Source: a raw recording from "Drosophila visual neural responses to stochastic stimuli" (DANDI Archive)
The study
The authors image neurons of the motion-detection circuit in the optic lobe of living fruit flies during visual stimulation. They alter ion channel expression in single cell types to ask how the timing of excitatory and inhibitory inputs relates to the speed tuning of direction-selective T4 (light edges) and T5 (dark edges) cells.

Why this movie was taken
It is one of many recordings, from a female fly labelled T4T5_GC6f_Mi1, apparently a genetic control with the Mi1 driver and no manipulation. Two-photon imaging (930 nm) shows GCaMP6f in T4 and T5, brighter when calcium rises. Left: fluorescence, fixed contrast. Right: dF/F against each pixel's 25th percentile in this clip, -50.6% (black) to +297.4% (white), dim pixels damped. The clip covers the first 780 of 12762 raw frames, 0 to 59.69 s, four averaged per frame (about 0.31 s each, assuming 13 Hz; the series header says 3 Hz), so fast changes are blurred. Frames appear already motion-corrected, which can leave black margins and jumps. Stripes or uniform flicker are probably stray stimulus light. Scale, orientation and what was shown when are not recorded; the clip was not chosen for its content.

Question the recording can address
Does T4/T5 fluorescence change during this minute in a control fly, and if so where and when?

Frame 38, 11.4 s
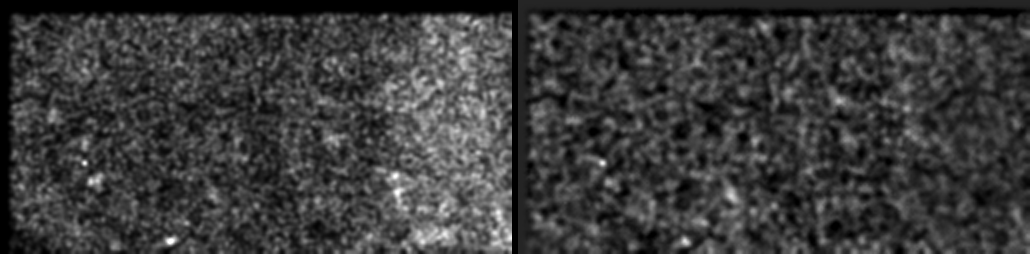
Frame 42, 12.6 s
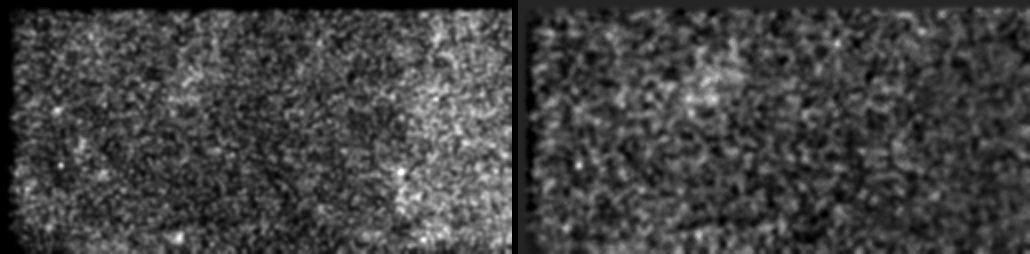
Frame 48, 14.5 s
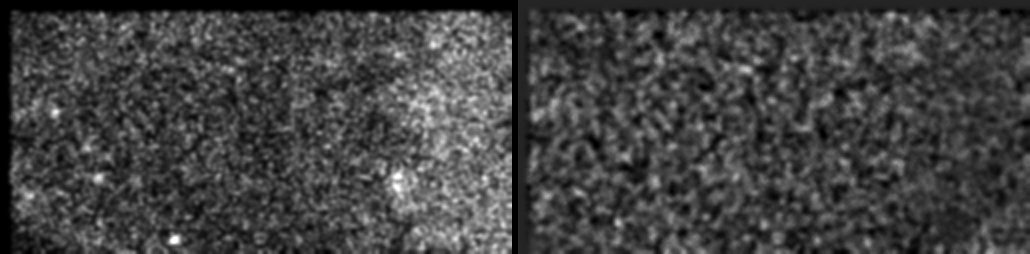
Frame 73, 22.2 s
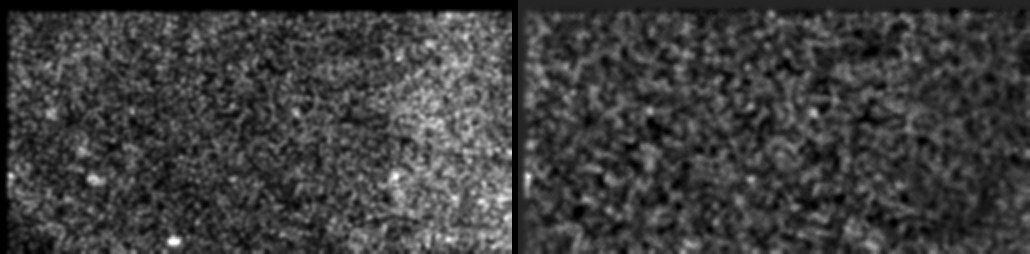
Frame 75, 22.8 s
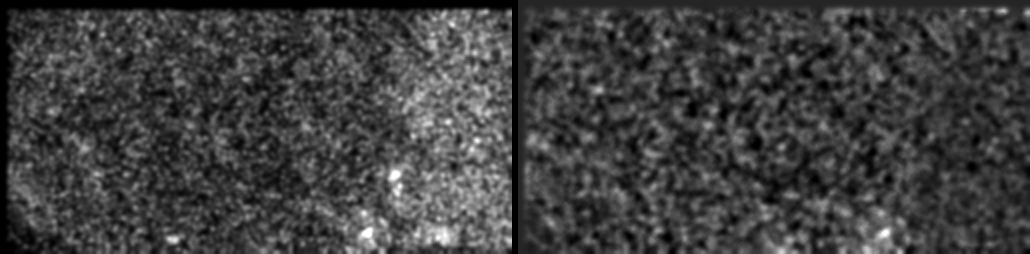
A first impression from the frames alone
Travelling calcium keeps its direction across a contrast change, then reverses for the next pair. Seen: activity leaves the lower margin near 12 s (light rising) and near 23 s (light falling). It approaches the margin near 34 s (rising) and near 47 s (falling). The shifts are larger than the tissue movement between the same frames. Known: T4 respond to moving light edges and T5 to dark edges, and both are retinotopic. Inferred: a light then a dark edge in one direction, followed by the same pair in the opposite direction. The earlier notes report the same reversal in two other Mi1 control flies. Each event has few frames, and the imaged plane may have changed between the pairs.

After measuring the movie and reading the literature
Fly motion cells fire in sequence, then reversed
In one fly, activity swept one way across the motion-sensing tissue as the stray light rose and again as it fell, then the opposite way for the next rise and fall, probably because a light and a dark edge crossed the screen first in one direction and then in the other.

What decides the cause cannot be tested here: the stimulus log is not stored, later repeats are not in the clip, and no marker identifies layers. I therefore confirm the pattern but call its interpretation partly supported.

T4 and T5 cells report moving light and dark edges and are laid out as a map of visual space. An edge crossing the view should light them up in order, and only in the subtype that prefers its direction.

Position-time plots show four short tracks. The first two, near 12 and 23-24 s, run from the lower margin toward the upper edge. The next two, near 34 and 47 s, run toward the margin. By band-wise search 4 of 4 have the stated direction and exceed quiet windows. The first two are strong. With fixed bands the last two barely exceed them in the left band, one narrow band gives the fourth the wrong sign, and a plane fit finds nothing for the fourth. Stray light rises, falls, rises and falls, one step per track. Tissue shifts were at most 3 px.

In other movies the reversal is clear for all four events in 2 of 5: one Mi1 control and one fly with toxin in Mi4, where the axis lies left-right. It is partial in another Mi1 control. One movie had too little activity; one moved too much, and its last two events did not align.

Two band features agree with textbook anatomy in this clip. The second pair lies 16-26 px from the first over y 50-100, though not at the lowest rows. A second band has tracks at 2 of 2 light-falling and 0 of 2 light-rising events. Neither is fully general: the shift is clean in one of two other flies measured and mixed in the other, and in rec_15983373 the corresponding band also responded to rising light. Naming these bands lobula plate layers and lobula is inference.

Averaging four raw frames limits the later tracks to about 4-6 frames, but would not be expected to create opposite slopes. The excerpt holds each event once.

The best explanation, at about 85%, remains a light then a dark edge in one direction, followed by the reversed pair. None of this is new: direction layers, ON and OFF selectivity and retinotopic maps are established, most closely in PMC8769539, and another study begins T4/T5 recordings with ON and OFF edges in four directions. The source paper could not be opened. The practical use is that response order and stray light suggest the probable stimulus timing.

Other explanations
1. Brain motion or a plane change (6%). For: margins drift, epoch correlations are 0.83-0.91, frame 78 shifts 3 px during E2, and rec_15983373 moves during E1 and E2. Against: tracks are much longer than the shifts, and the reversal is clear in two other flies with different motion.
2. Sweeping stray light (5%). For: it changes at every event and spoils the plane fit in rec_15982557. Against: in the main clip the tracks stay in depth bands and the x 20-60 band shows none by eye. I did not test an identified unlabelled region.
3. Spontaneous travelling activity (1%). Against: similar frames in this clip and the two clear movies.
4. Moving stimuli, but a different sequence, such as E3 or E4 not being a simple reversed edge (3%). For: both are short and weak here, and E3 and E4 do not align in rec_15982497. Against: rec_15983373 and rec_15983252 show clean reversals for both.

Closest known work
Nearest: PMC8769539 (Henning 2022; opened, passages). Same: GCaMP6f in T4/T5 terminals, ON and OFF edges in eight directions, receptive-field centres and retinotopic tuning maps in the lobula plate. Differs: tuning maps rather than the order of activation in one raw sweep. Left as new: nothing beyond this particular example.
PMC7069908 (review; opened, passages): T4 ON and T5 OFF edges, four directions in four layers, adjacent layers opposite. Differs: no raw sequence.
PMC5582866 (Haag 2017; opened, passages): direction selectivity ~0.8 per layer with ON and OFF edges. Differs: averaged responses.
PMC13211874 (opened, passages): T4/T5 recordings always started with ON and OFF edges in four directions, to select terminals. A likely analogue of this minute; different study.
PMC5047565 (opened, passages): direction-specific lobula plate regions, with gratings.
PMC6361130 and PMC10673857 were opened for background only.

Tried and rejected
Whole-field plane fit: agreed in rec_15983373 and rec_15983252, failed for E4 here and for E1 and E4 in rec_15982557; it mixes bands and stray light. It is reported as counter-evidence, not discarded. The wrong-sign E2 track at x 138-178 in rec_15983373 (-7.5) lies next to a motion jump at frames 70-73. The wrong-sign E4 track at x 125-140 here is unexplained. Stationary patches were not counted as travelling. Stimulus-log alignment, later repeats and an anatomical marker could not be tested.

